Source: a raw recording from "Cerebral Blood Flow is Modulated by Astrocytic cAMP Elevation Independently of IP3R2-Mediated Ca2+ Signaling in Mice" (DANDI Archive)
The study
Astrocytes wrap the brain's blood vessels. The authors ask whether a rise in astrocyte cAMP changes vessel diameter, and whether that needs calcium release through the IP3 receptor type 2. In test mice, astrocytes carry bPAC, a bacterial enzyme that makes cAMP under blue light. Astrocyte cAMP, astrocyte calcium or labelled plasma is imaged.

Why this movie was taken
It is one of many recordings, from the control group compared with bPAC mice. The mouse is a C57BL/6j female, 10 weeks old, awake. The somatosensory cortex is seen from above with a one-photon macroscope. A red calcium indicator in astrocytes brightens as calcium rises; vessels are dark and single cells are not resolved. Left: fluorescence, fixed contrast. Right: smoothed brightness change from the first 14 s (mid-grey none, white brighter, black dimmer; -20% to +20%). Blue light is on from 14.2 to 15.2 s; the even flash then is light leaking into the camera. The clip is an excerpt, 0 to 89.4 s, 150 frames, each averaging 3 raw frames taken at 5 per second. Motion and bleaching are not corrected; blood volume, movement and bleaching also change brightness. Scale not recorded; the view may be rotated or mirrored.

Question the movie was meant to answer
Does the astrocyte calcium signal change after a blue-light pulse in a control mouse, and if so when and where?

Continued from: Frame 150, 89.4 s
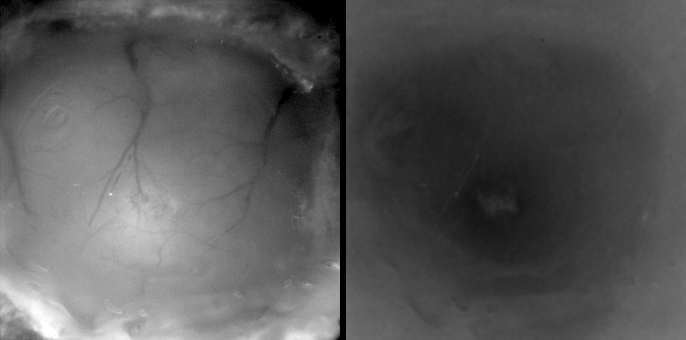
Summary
Astrocytes wrap the cortical vessels and raise calcium largely through IP3R2, often when arousal releases noradrenaline. Their pooled indicator signal also passes through blood, so it mixes calcium with blood volume. This cortex rested at a low level, about 7-12% below the average of the first 14 s, and rose from it in spontaneous events: to about 10% above average near 4 s, a smaller rise before the pulse, about average near 32 s, 5% above near 52 s and 3% above near 69 s. The three large events stood 14-16% above the quiet level and lasted 5-9 s at half height. The brain shifted slightly during or just before them, and hardly moved during the low states at 36-46 s and 75-89 s. The signal lagged movement by about 2 s, close to the 2.5 s reported for astrocyte calcium in walking mice (PMC10278990). Vessel shadows deepened as the tissue brightened, while bone outlines did not, which fits brighter tissue emission rather than a brighter lamp or emptied surface vessels. Arousal-linked astrocyte calcium is therefore my leading explanation, with blood volume, movement and modest bleaching contributing. The pulse lifted tissue and bone together (14.4 s), and this leaked light was gone by 15.6 s. No calibre change was resolved.

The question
I saw no astrocyte calcium increase attributable to the pulse, early or late, in any region. At 15.6 s the cortex is within a percent or two of its pre-pulse level, and it stays there, at most about 1% higher, until 16.8 s. In a bPAC mouse from the same study the signal was still roughly 15-18% up just after the pulse and took seconds to decay, so a response of that kind would have been seen. The dimming from 17 s is a return to the quiet level after a small movement-linked rise that preceded the light. The later rises came at irregular times, from 17 s after the pulse, mostly with movement. Calcium cannot be read during the pulse, and a small response, or one masked by blood volume, remains possible in this single trial.

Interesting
1. The cortex beside the ring-like feature usually rises and falls first, and the tissue around the mottled patch follows, 0.2-1.5 s later on the rise, yet is deepest when low states last. I am confident of the order, not its cause: noradrenaline may reach territories at different times, or blood supply may differ. Haemoglobin reflectance imaging and lag maps across trials could test it.

2. The mottled dark patch that I took for fine vessels, and the short line beside a branch, brighten with the flash and swing less than their surroundings. In a recording of the same window a week later the line is gone and the patch has lost its dark pattern, while the vessels persist. The line is probably a fibre and the patch surface residue or old blood; confidence is good for the line, moderate for the patch. Cleaning the window and two-photon imaging would settle it.

3. Rises follow movement and low states coincide with stillness. Two other awake controls show a similar lag, and this mouse under anaesthesia shows no such events. Confidence in arousal is moderate and in calcium rather than blood moderate; pupil and locomotion recording, a calcium-insensitive fluorophore, and IP3R2-knockout mice would separate behaviour, blood and calcium.

